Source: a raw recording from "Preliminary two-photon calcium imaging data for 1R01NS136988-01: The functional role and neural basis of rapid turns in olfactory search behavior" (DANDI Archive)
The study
The authors image GLNO neurons, which relay self-motion information through the paired noduli to the heading (EPG) neurons of the fly central complex, in tethered flying Drosophila during mechanical or visual stimulation simulating rotation at different speeds. They ask how mechanosensation contributes to estimating self-rotation during rapid turns.

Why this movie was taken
It is one of many raw recordings and was not chosen for what it shows; this session used visual yaw motion. Female sub-20, 3 days old, R76E11-Gal4 driving GCaMP7f and tdTomato. The two noduli lie one above the other; which is the fly's left is not stated. Left panel: GCaMP7f, brighter with calcium. Right panel: tdTomato, activity-independent reference, same field. Channels were assigned from their dynamics because the file's labels appear swapped. The clip is a 0 to 59.67 s excerpt (raw frames 1392-2333 of 3109), 6 raw frames averaged per frame, about 0.38 s apart, background-subtracted and smoothed, with a separate fixed contrast per panel. No motion or bleaching correction was applied. Stimulus times, wing movements and scale are not given; the picture may be rotated or mirrored.

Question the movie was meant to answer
Does GCaMP signal in the two noduli change over time during a visual yaw session, and is any change shared between them or different, relative to tdTomato?

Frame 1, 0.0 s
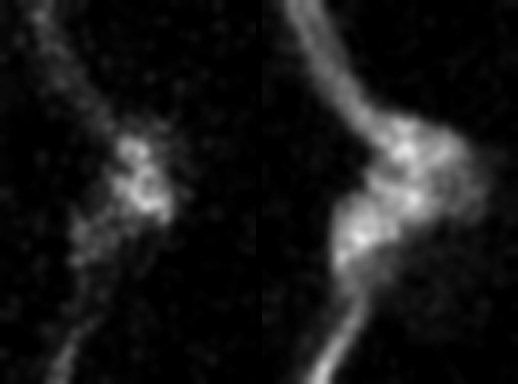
GLNO neurons carry self-rotation signals into the fly's central complex, and the tdTomato reference shows their terminals filling the two adjoining noduli, with an axon bundle reaching each. From other work, these cells collect input in the gall and lateral accessory lobe and synapse in the noduli onto PEN neurons. PEN cells in turn shift the EPG heading bump around the compass, so an imbalance between left and right input could tell the compass which way, and how fast, the fly is turning. GCaMP7f reports calcium in these terminals, which rises when spikes or other depolarisation open calcium channels. The recording asks whether visual yaw motion changes that calcium in both noduli together or in opposite directions.

At the start, the upper nodulus holds the higher calcium signal: GCaMP is bright in a looping cluster of terminals within it but faint in the lower nodulus and along both tracts. tdTomato is strong in both noduli, so a lack of labelled terminals does not explain the dim lower side. The upper GLNO terminals are probably more active, although unequal GCaMP expression or focal depth could contribute. One frame cannot say whether this imbalance is a response to motion or a standing baseline; changes over time will be the better test.

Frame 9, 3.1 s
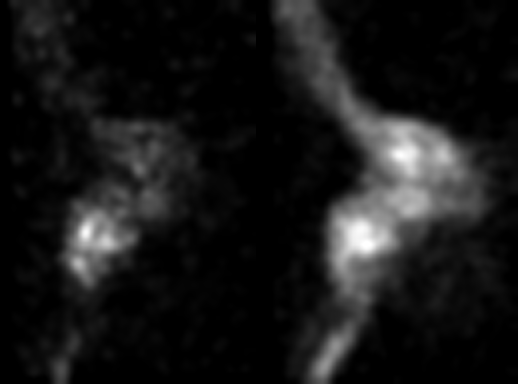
The two noduli have swapped activity: GLNO terminals in the upper one lost calcium, and those in the lower one then gained it abruptly. Upper GCaMP stays high until about 1.5 s, then sags through 2.7 s while the lower nodulus remains faint. By 3.1 s the lower terminals are the brightest and the upper ones only a dim mesh. tdTomato keeps both noduli and tracts in place, with only modest brightness shifts, so movement out of focus or unequal expression cannot explain the reversal. The opening imbalance was therefore at least largely activity, not a fixed baseline.

Opposite changes fit a left-right code for turn direction, with the lower GLNO population probably excited by a new rotation direction or by the fly's own turn attempt. The upper decline began before the lower rise, so drive to the upper side may have ebbed before the switch. Without stimulus or wing records, the trigger remains unknown.

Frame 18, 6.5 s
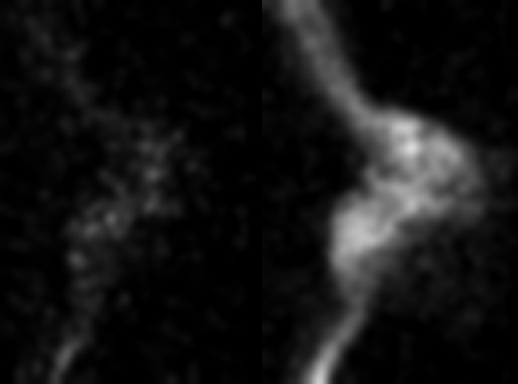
The lower GLNO terminals complete a burst of about three seconds and then fall quiet, leaving both noduli at low calcium for the first time. Their GCaMP climbs to a broad peak from 3.8 to 4.6 s, filling most of the lower nodulus, weakens by 5.4 s and is nearly gone by 6.1 s. GCaMP7f clears over a fraction of a second to about a second, so the drive probably weakened around 5 s and then stopped, or inhibition cut it off.

The upper terminals stay faint throughout and do not rebound as the lower ones fall silent. The two sides are therefore not locked in a strict seesaw, and the quiet state fits a pause in rotation or in the fly's turning, though neither was recorded. tdTomato still outlines both noduli, but it dims in the lower one alongside GCaMP. Some GCaMP light may leak into that channel, or focus may have shifted slightly; either is too small to explain the near-total GCaMP loss.

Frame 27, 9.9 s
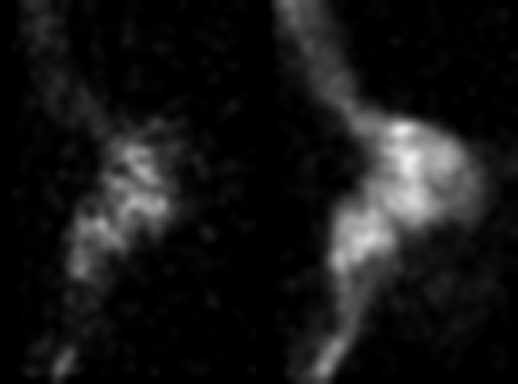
After the lull, the upper GLNO terminals fire first, the lower ones then take a short turn of under a second, and activity returns to the upper side by the end of the interval. Both sides are still quiet at 6.9 s. By 7.6 s GCaMP has jumped in the upper nodulus alone, where it stays high through 8.8 s. At 9.2 s the lower terminals take the lead, and at 9.6 s they peak while the upper signal has sunk to its resting level. By 9.9 s the upper terminals lead again and lower GCaMP is already falling.

Both noduli look raised at 9.9 s, but this is most likely a handover rather than shared drive: lower GCaMP has lost just over half of its rise in one 0.4 s step, close to what the indicator alone would do once input stopped (half-decay about 0.28 s in fly neurons, PMC10060165). The upper decline and recovery within about a second show that the signal feeding these cells can reverse quickly, as a turn signal would need to. tdTomato varies by a tenth or so, too little to produce these one-sided jumps.

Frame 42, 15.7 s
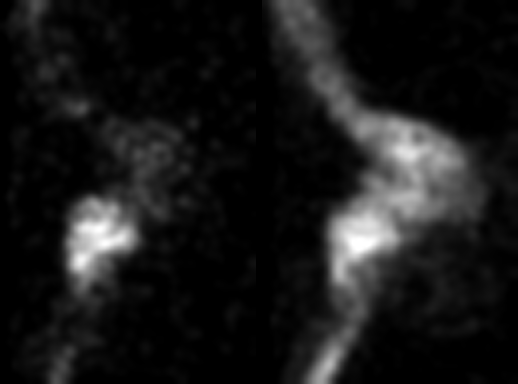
The upper GLNO terminals dominate for most of five seconds in two bursts, a strong one and then a weaker, uneven one, before the lower terminals take over. Upper GCaMP is strong from 10.3 to 12.2 s while the lower nodulus fades to a weak mesh. It collapses by 13.0 s, leaving both sides low, but climbs again from 13.4 s to a second peak at 14.2 s, about two thirds as high as the first, which needs fresh calcium entry. It then ebbs through 15.3 s as the lower terminals rise, and at 15.7 s these are intensely bright while the upper ones are at their faintest in this interval.

The lapse at 13.0 s differs from the earlier lull, because the same side resumes: upper drive paused or dipped without the lower cells being released. As in the first switch, upper calcium is already falling before the lower rise. Repeated opposite bursts strengthen the direction-code interpretation, with opposed inputs upstream and perhaps some cross-inhibition. Lower tdTomato also brightens at 15.7 s, possibly through GCaMP bleed-through, but far less than GCaMP does.

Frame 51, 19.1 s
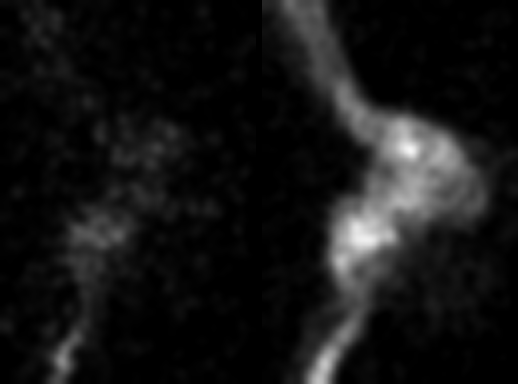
The lower GLNO terminals hold a sustained burst for nearly three more seconds and then shut off, returning both noduli to low calcium. Their GCaMP fluctuates around a high plateau from 15.7 to 18.4 s, easing only slightly at the end, then collapses by 19.1 s. GCaMP7f would have faded well before then without continued input, so drive to these cells probably persisted with little adaptation and then stopped abruptly or was cut off by inhibition.

The upper terminals stay faint throughout and again show no rebound, as after the first lower burst. The similar length of the two bursts could reflect timed visual motion, but two examples cannot exclude self-generated turns. Lower tdTomato dims by only about a tenth as GCaMP loses most of its rise, so this collapse is a calcium change rather than loss of focus; the small dimming in step with GCaMP fits modest bleed-through. The lower axon tract keeps some GCaMP signal as its terminals dim, perhaps because calcium clears more slowly there.

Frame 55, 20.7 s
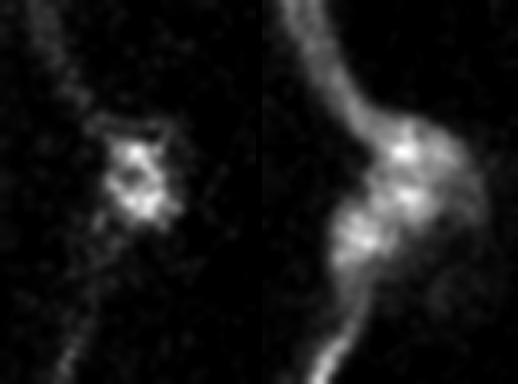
The upper GLNO terminals take over after a lull of under a second, again leaving one nodulus active and the other quiet. Both are still dim at 19.5 s. Upper GCaMP then appears in two patches at 19.9 s, spreads through the inner part of the nodulus by 20.3 s and is brightest at 20.7 s, with a fainter rise along its axon tract. Lower GCaMP fades over the same frames, so residual lower calcium may be clearing as upper drive builds.

The lower-burst, lull, upper-burst order matches that around 3 to 8 s, with the two upper onsets about 12 s apart. This favours a repeating visual stimulus over spontaneous turns, though two cycles are weak evidence. The outer flank of the upper nodulus contains tdTomato but little GCaMP, perhaps because neurites there are less active or express less indicator. tdTomato shifts slightly, through focus or bleed-through, too little to account for the calcium rise.

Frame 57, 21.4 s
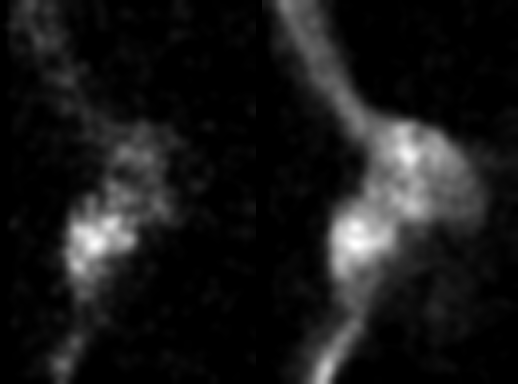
The GLNO populations hand over directly from upper to lower, with no silent gap this time. At 21.0 s upper GCaMP has eased but still dominates, while lower terminals next to it show a faint rise; by 21.4 s the lower nodulus is bright and the upper one only a dim mesh. The opposed changes overlap within about 0.7 s, and upper drive had probably weakened or stopped by about 21 s, leaving indicator decay to account for some of the remaining upper signal. This fits a reversal of the rotation signal better than a pause, perhaps sharpened by cross-inhibition, which calcium alone cannot show.

The lower terminals take the lead about 1.5 s after the upper onset, close to the 7.6 to 9.2 s sequence one putative 12 s cycle earlier. That strengthens the case for a repeating stimulus; an upper rebound soon, as at 9.9 s, would strengthen it further. Lower tdTomato also brightens, perhaps through bleed-through or focus, but less than GCaMP.

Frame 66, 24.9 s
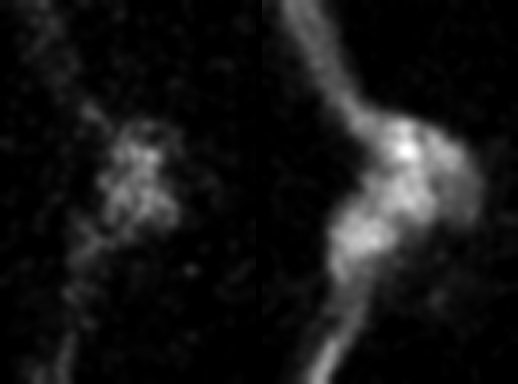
The lower GLNO terminals finish another burst and hand activity back to the upper ones, with no silent gap. Lower GCaMP is strongest at 21.4 to 22.2 s, drops to a weaker plateau by 22.6 s and holds there through 23.7 s, with a small resurgence at 23.3 s. It then fades as the upper terminals rise by 24.5 s and clearly lead at 24.9 s. The step down followed by a partial recovery suggests that drive to the lower side weakened and wavered, rather than the cells simply adapting. Upper activity is only moderate so far.

The order of events still copies the pass about 12 s earlier: an upper burst, a lower burst, then the upper side again. What differs is balance, because the lower burst lasts at least 2.3 s where its counterpart at 9.2 s lasted under one, and the upper return comes about two seconds late and weaker. A repeating stimulus with something added, such as the fly's own turning, would fit; so would irregular turns. The two sides still trade places, probably through opposed inputs. tdTomato still outlines both noduli, with lower dimming far smaller than the GCaMP fall.

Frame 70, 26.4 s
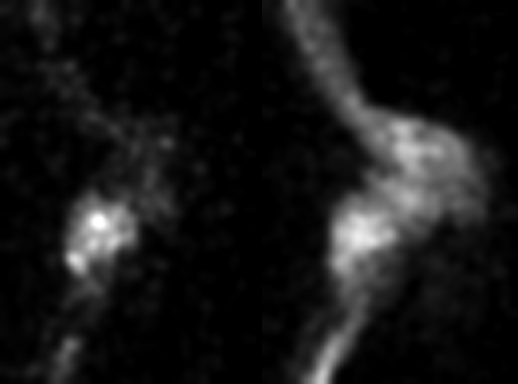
The upper GLNO terminals manage only a brief, weak burst before both sides go quiet and the lower terminals fire again. Upper GCaMP has largely collapsed by 25.2 s, about a second after it began to rise, so the drive must have stopped soon after it arrived. The loss comes before any strong lower rise, so competition from an already active lower population is unlikely to have caused it. Both noduli are low at 25.6 s; lower calcium then rises across the whole nodulus by 26.0 s and by 26.4 s peaks in two spots, perhaps large boutons with greater calcium entry.

The upper collapse comes 12 to 13 s after the one at 13.0 s, so it keeps to the putative cycle. The outcome does not: then the upper side resumed, now the lower side fires instead. A repeating rotation signal could be dipping at this point, with a bias toward the lower population in this pass turning the dip into a lower burst. The bias might come from the fly's own turning, which was not recorded. Lower tdTomato changes little across the switch, so the onset reflects calcium.

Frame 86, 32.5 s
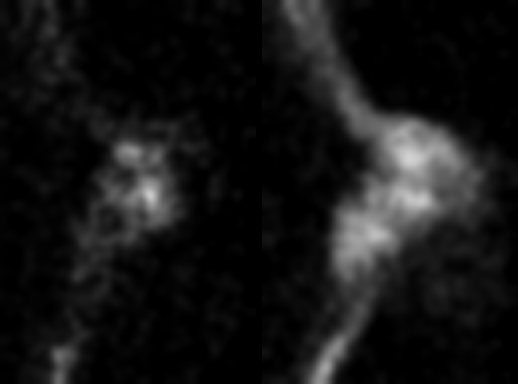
The lower GLNO terminals stay in charge for about five seconds, but in three pulses rather than one burst, before both sides go quiet and the upper side takes over. The pulse at 26.4 s is already nearly spent at 27.2 s. Lower GCaMP then leaps by 27.5 s to a peak at 27.9 s, sags to about half at 28.7 s, and climbs again to a broad peak from 29.8 to 31.0 s. Each rise needs renewed calcium entry, so drive waxed and waned, perhaps with turn speed; simple adaptation would only decline. Lower calcium is nearly gone by 31.7 s, the upper terminals are still dim at 32.1 s, and they rise moderately in patches at 32.5 s.

The upper cells stay silent in the gaps between lower pulses, so a lapse on one side does not release the other. The upper onset follows the one at 19.9 s by about 12.6 s, and the lower run before it also lines up with the 15.7 to 18.4 s burst, which supports a repeating input despite the odd balance of this pass. Lower tdTomato dims with GCaMP while upper tdTomato patches brighten, suggesting modest bleed-through, but the GCaMP reversal is far larger.

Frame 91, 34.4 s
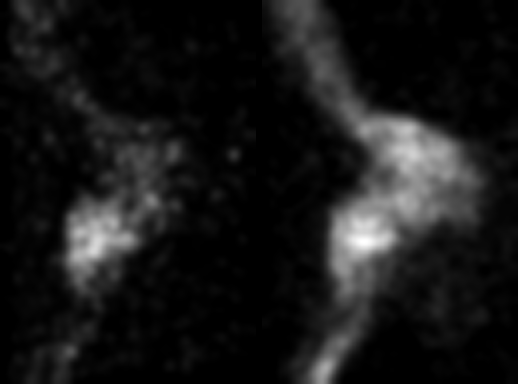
The upper GLNO terminals fire a burst of about two seconds, then give way to the lower ones. Upper GCaMP is strongest at 32.9 s, with a faint rise along its axon tract, then declines stepwise through 34.0 s while the lower terminals stay weak. By 34.4 s the lower nodulus is bright throughout and the upper one is a dim mesh. As in the first switch, the upper side wanes before the lower rises, so its drive probably ebbed or adapted first. Inhibition from the lower population could at most have finished the decline.

This is the third time an upper burst has given way to the lower side within two seconds, after 7.6 to 9.2 s and 19.9 to 21.4 s, at intervals of 12 to 13 s. Irregular self-generated turns would be unlikely to keep that spacing. The upper population's bursts have so far tended to be shorter than the lower's, so input may favour one direction, or the upper cells may adapt faster; without the stimulus record these cannot be separated. Lower tdTomato rises by about a fifth only when lower GCaMP does, which fits bleed-through better than a change of focus.

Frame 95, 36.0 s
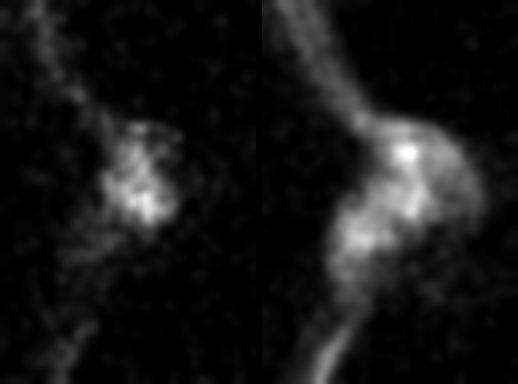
The lower GLNO terminals fire only briefly before activity passes back to the upper ones, with calcium falling on one side before it rises on the other. Lower GCaMP holds high through 34.8 s and has lost nearly half its rise by 35.2 s, while the upper terminals are still a dim mesh. By 35.6 s the upper side already leads, with some lower signal left, and by 36.0 s the upper nodulus dominates, with a faint rise along its axon tract. The overlap at 35.6 s is probably residual lower calcium clearing as new upper drive builds.

This lower burst lasted only about a second, so the longer lower bursts I noted at 34.4 s are a loose tendency rather than a fixed property of those cells. It is as short as the one at 9.2 s, two putative cycles earlier, and again leads straight to strong upper activity; the longer burst at 21.4 s now looks like the exception. Because the fall came first, lower drive probably ebbed before any cross-inhibition from active upper cells. Lower tdTomato stays bright at 35.2 s as GCaMP falls, so lost focus does not explain the decline.

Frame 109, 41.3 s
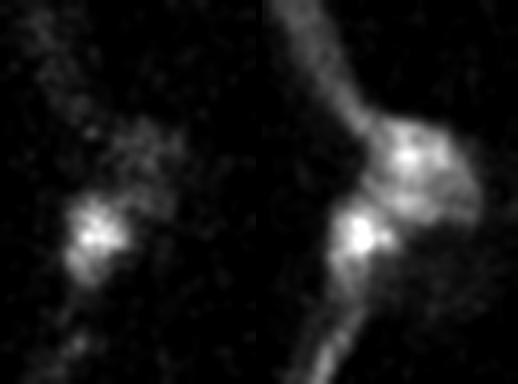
The upper GLNO terminals dominate for most of five seconds in two bursts, then hand over to the lower ones. Upper GCaMP peaks near 36.7 s, eases by 37.9 s and falls low at 38.6 to 39.0 s, while tdTomato still outlines both noduli. It climbs again by 39.4 s, which needs fresh calcium entry, then fades by 40.5 s, before the lower nodulus is intensely bright at 41.3 s. During the dip the lower terminals stay close to their resting level and the upper side remains the brighter, so upper drive lapsed without the lower cells being engaged.

That double burst, with its central lapse, resembles the upper run from 10.3 to 14.9 s, two cycles of about 12 to 13 s earlier. The same input seems to have come round again. This long run of upper activity also weakens the idea that upper cells adapt faster; the input schedule probably sets burst length. The same inner loop of terminals lights up in both bursts while the tdTomato-rich outer flank stays dim, so that difference is stable, whether from expression or neurite type. Lower tdTomato brightens at 41.3 s, probably partly bleed-through.

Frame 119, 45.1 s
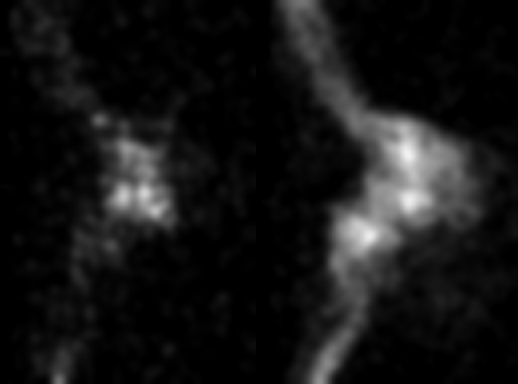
The lower GLNO terminals fire for over two seconds, both sides fall quiet, and the upper terminals then take over. Lower GCaMP stays high from 41.3 to 43.6 s, strongest at 42.5 s, then drops sharply by 44.0 s and is only a faint mesh at 44.4 s. That fall is about as fast as GCaMP7f clears, so drive probably stopped soon after 43.6 s rather than tapering. The upper terminals are still faint at 44.4 s and light up in their inner loop by 45.1 s, so active upper cells are unlikely to have ended the lower burst. More likely the input itself stopped, then returned favouring the other side.

The lower axon tract brightens during the burst and stays visible as its terminals dim, fitting slower calcium clearance there, as suggested at 19.1 s. At 45.1 s tdTomato brightens in patches matching the upper GCaMP spots while the lower side dims, supporting modest bleed-through, but the GCaMP reversal is far larger.

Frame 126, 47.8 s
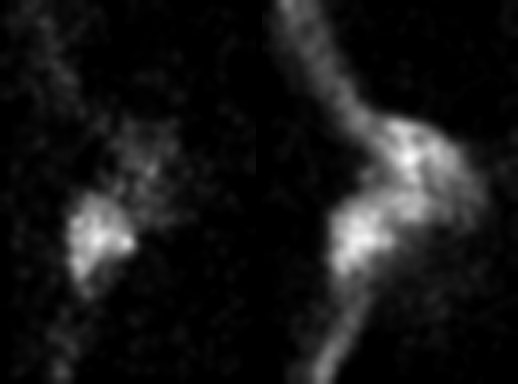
The upper GLNO terminals complete a burst of about two seconds and hand over gradually to the lower ones. Upper GCaMP is high from 45.5 to 46.3 s in the inner loop, then weakens by 46.7 s as the lower terminals begin to brighten slightly. At 47.0 s both sides are low, the upper one still somewhat ahead. The lower side leads modestly at 47.4 s and is intensely bright across its nodulus at 47.8 s.

Upper drive thus ebbs over more than a second before the lower terminals fire strongly, with little calcium on either side in between. That fits a rotation signal slowing through zero before it reverses. Release of the lower cells from inhibition followed by new excitation is also possible, and calcium alone cannot separate these; the silent gaps seen elsewhere show that release is not automatic. Upper burst then lower burst again follows the order seen at 32.5 to 34.4 s, about 13 s earlier. tdTomato changes far less in both noduli, so the exchange is activity.

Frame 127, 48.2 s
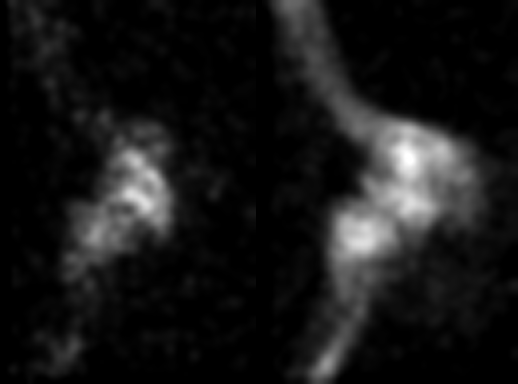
The GLNO populations reverse again within a single 0.4 s step, cutting short the lower burst that had only just peaked. Lower GCaMP falls to roughly half and loses its brightest spots, while the upper terminals light up strongly in the same inner loop as in earlier bursts, with the outer flank still dim. The lower signal that remains is probably calcium and indicator clearing after drive stopped, rather than both populations being driven together.

The lower burst stayed high for well under a second, among the shortest so far, so the switch at 47.8 s was only a brief excursion. Most earlier lower bursts ebbed before the upper side rose; here the fall and rise cannot be ordered, so an abrupt reversal of the rotation signal or inhibition from newly active upper cells could each explain it. A quick body turn by the fly is also possible. tdTomato shifts slightly, with a modest lower dimming, too little to produce opposite GCaMP changes.

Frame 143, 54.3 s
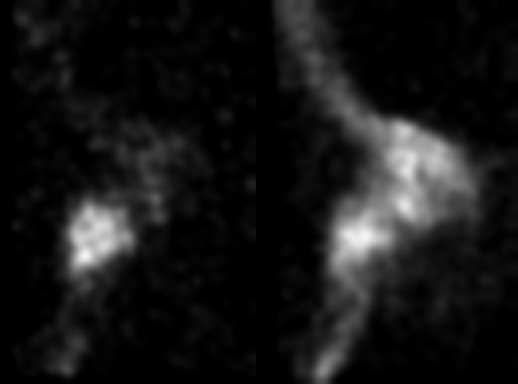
The GLNO populations trade activity three times in six seconds: upper to lower, back to upper, then to lower again. Upper GCaMP is high from 48.6 to 49.7 s while the lower terminals fade to a faint mesh, confirming that the lower signal at 48.2 s was mostly residual calcium. The lower side leads only briefly and moderately at 51.3 s, the upper side has regained the lead by 52.0 s, and the lower nodulus is intensely bright by 54.3 s.

Before each lower takeover, upper calcium is already waning (50.1 and 53.2 s) with the lower terminals still faint, so active lower cells probably do not start the upper decline. Fading upper input is the simpler explanation. The lower response at 51.3 s is a complete small pulse, weaker in the frames on either side and reaching about half the rise of the next burst, so a slower or briefer rotation signal can drive these terminals partway. It falls where the upper side lapsed at 13.0, 25.6 and 39.0 s, as if a recurring dip in the input sometimes crosses over to the lower side. tdTomato varies modestly in both noduli, far less than the repeated GCaMP reversals.

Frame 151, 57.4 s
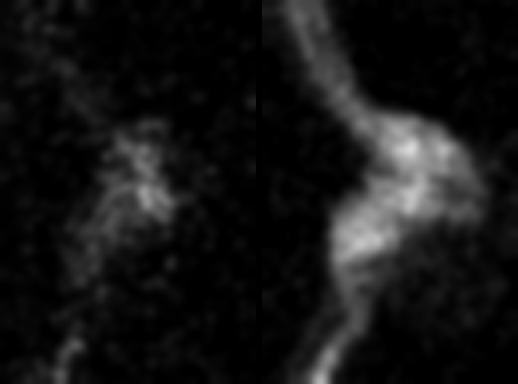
The lower GLNO terminals hold their burst for about two seconds, then lose calcium quickly before the upper ones begin a moderate response. Lower GCaMP stays high from 54.3 to 56.2 s, its brightest spots shifting within the nodulus, but falls to a weak mesh by 57.0 s while the upper terminals are still faint. By 57.4 s the upper inner loop leads, with only a trace of lower signal left. Sustained drive that stopped abruptly fits this better than gradual adaptation. Because the fall again came first, upper activity probably did not cause it; a rotation signal ending or crossing zero before reversing is simpler.

The lower axon tract again outlasts its terminals. The tissue shifted during the burst and dimmed both tracts in both channels, so their calcium cannot be followed then. From 56.6 to 57.4 s, however, lower tract tdTomato is nearly steady while terminal GCaMP loses most of what remains and tract GCaMP falls much less, which favours slow calcium clearance over focus. Lower tdTomato in the nodulus dims modestly, yet it remains strong, so the GCaMP reversal is mainly activity.

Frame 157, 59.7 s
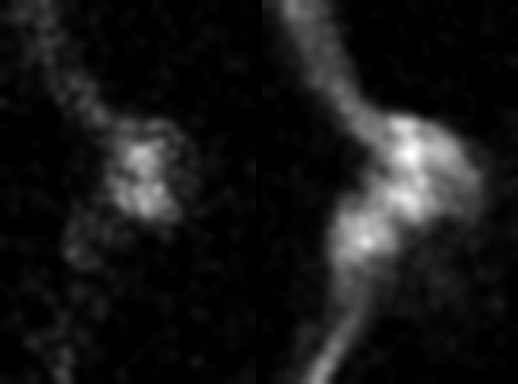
The upper GLNO terminals build the moderate response seen at 57.4 s into a full burst of about two seconds, so that frame had caught the onset. GCaMP jumps by 57.8 s and stays on a high plateau through 59.3 s, which needs continued calcium entry, then eases by 59.7 s. The lower terminals stay faint throughout, so the upper side again wanes before any lower rise, and the clip ends before a handover could show.

The upper axon tract brightens more slowly and is clearest at 59.3 s, probably because calcium builds and clears more slowly there. The lower tract loses GCaMP over this interval while its tdTomato stays strong, favouring slow calcium clearance over focus for its earlier persistence. Across the minute, calcium mostly alternates between the noduli, and the order of bursts recurs about every 12.6 s: upper onsets near 7.5, 19.9, 32.5, 45.1 and 57.5 s each follow a lower burst and a lull or low crossing. Such regularity points to a repeating rotation stimulus as the pacemaker, with changes of balance between passes added by the fly's own turning or state. Neither was recorded, so this remains an inference.

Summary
GLNO neurons bring self-rotation signals to the paired noduli. From other work, they synapse on PEN neurons (PMC9477501), whose calcium differs between the noduli with turning velocity in walking flies and which shift the EPG heading bump (PMC5440168), so left-right imbalance could report turn direction and speed. Here, calcium mostly alternated between the two GLNO populations. The upper terminals led at 0.0 s, the lower ones took over by 3.1 s, and both were quiet by 6.1 s. Further exchanges followed throughout the minute, including a lower burst from 15.7 to 18.4 s, three lower pulses between 26.0 and 31.4 s, an upper run with a lapse from 36.0 to 40.5 s, and quick reversals at 47.8 and 48.2 s. The upper side led again from 57.4 s to the end.

Individual bursts lasted from under a second to about four seconds, but the sequence recurred about every 12.6 s. Upper onsets near 7.5, 19.9, 32.5, 45.1 and 57.5 s mark the repeats. Calcium on the active side often fell before the other side rose, so opposed, changing input is a simpler explanation than either side switching the other off.

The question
The movie answers this largely. GCaMP clearly changes in both noduli, and the dominant pattern is opposite (correlation about -0.7): upper high with lower low at 0.0, 45.1 and 59.7 s, and the reverse at 3.1, 15.7 and 54.3 s. The sides can also be low together, as at 6.5 and 25.6 s. Apparent joint elevation, at 9.9 and 48.2 s, is a handover with residual calcium. tdTomato varies by 8 to 10% where GCaMP varies by about 60%. Its changes follow GCaMP in the same terminals while the GCaMP-poor flank stays steady, so bleed-through is the likely main source, with slight tissue movement added.

The recurrence suggests a repeating visual stimulus. A second visual session from this fly and one from another fly show similar periods of 12.2 to 12.6 s; a third visual fly shows a weaker one near 13.4 s, and two mechanosensory sessions show no clear one. Without stimulus or wing records, the movie cannot prove that visual yaw drives the alternation, separate it from turns the fly makes in response, or say which direction each side prefers.

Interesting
First, the repeats are not identical. From about 21 to 31 s the balance tips to the lower side: the upper return at 24.9 s is weak, and a lower burst at 26.4 s fills the phase where the upper side merely lapsed at 13.0 and 39.0 s. The fly's own turning or state may add to the visual signal. Confidence is high for the recurrence, low for the cause of the variation. Aligning stimulus and wing records to these traces would test it.

Second, the upper nodulus's inner loop repeatedly carries most of its calcium, while its tdTomato-rich outer flank hardly changes between upper bursts and rests (45.1, 59.7 s). The flank may hold another labelled cell type, less active neurites, or less GCaMP. Confidence is high for the pattern, low for the cause. Single-cell labelling and GCaMP antibody staining would separate these.

Third, axon-tract calcium trails terminal calcium by roughly 0.4 to 0.8 s: it outlasts it at 19.1, 44.4 and 57.4 s, and the upper tract peaks late at 59.3 s. Slower calcium handling in the axons could explain this. Confidence is moderate for the delay, low for the mechanism. Faster volumetric imaging with evoked spikes would test it.

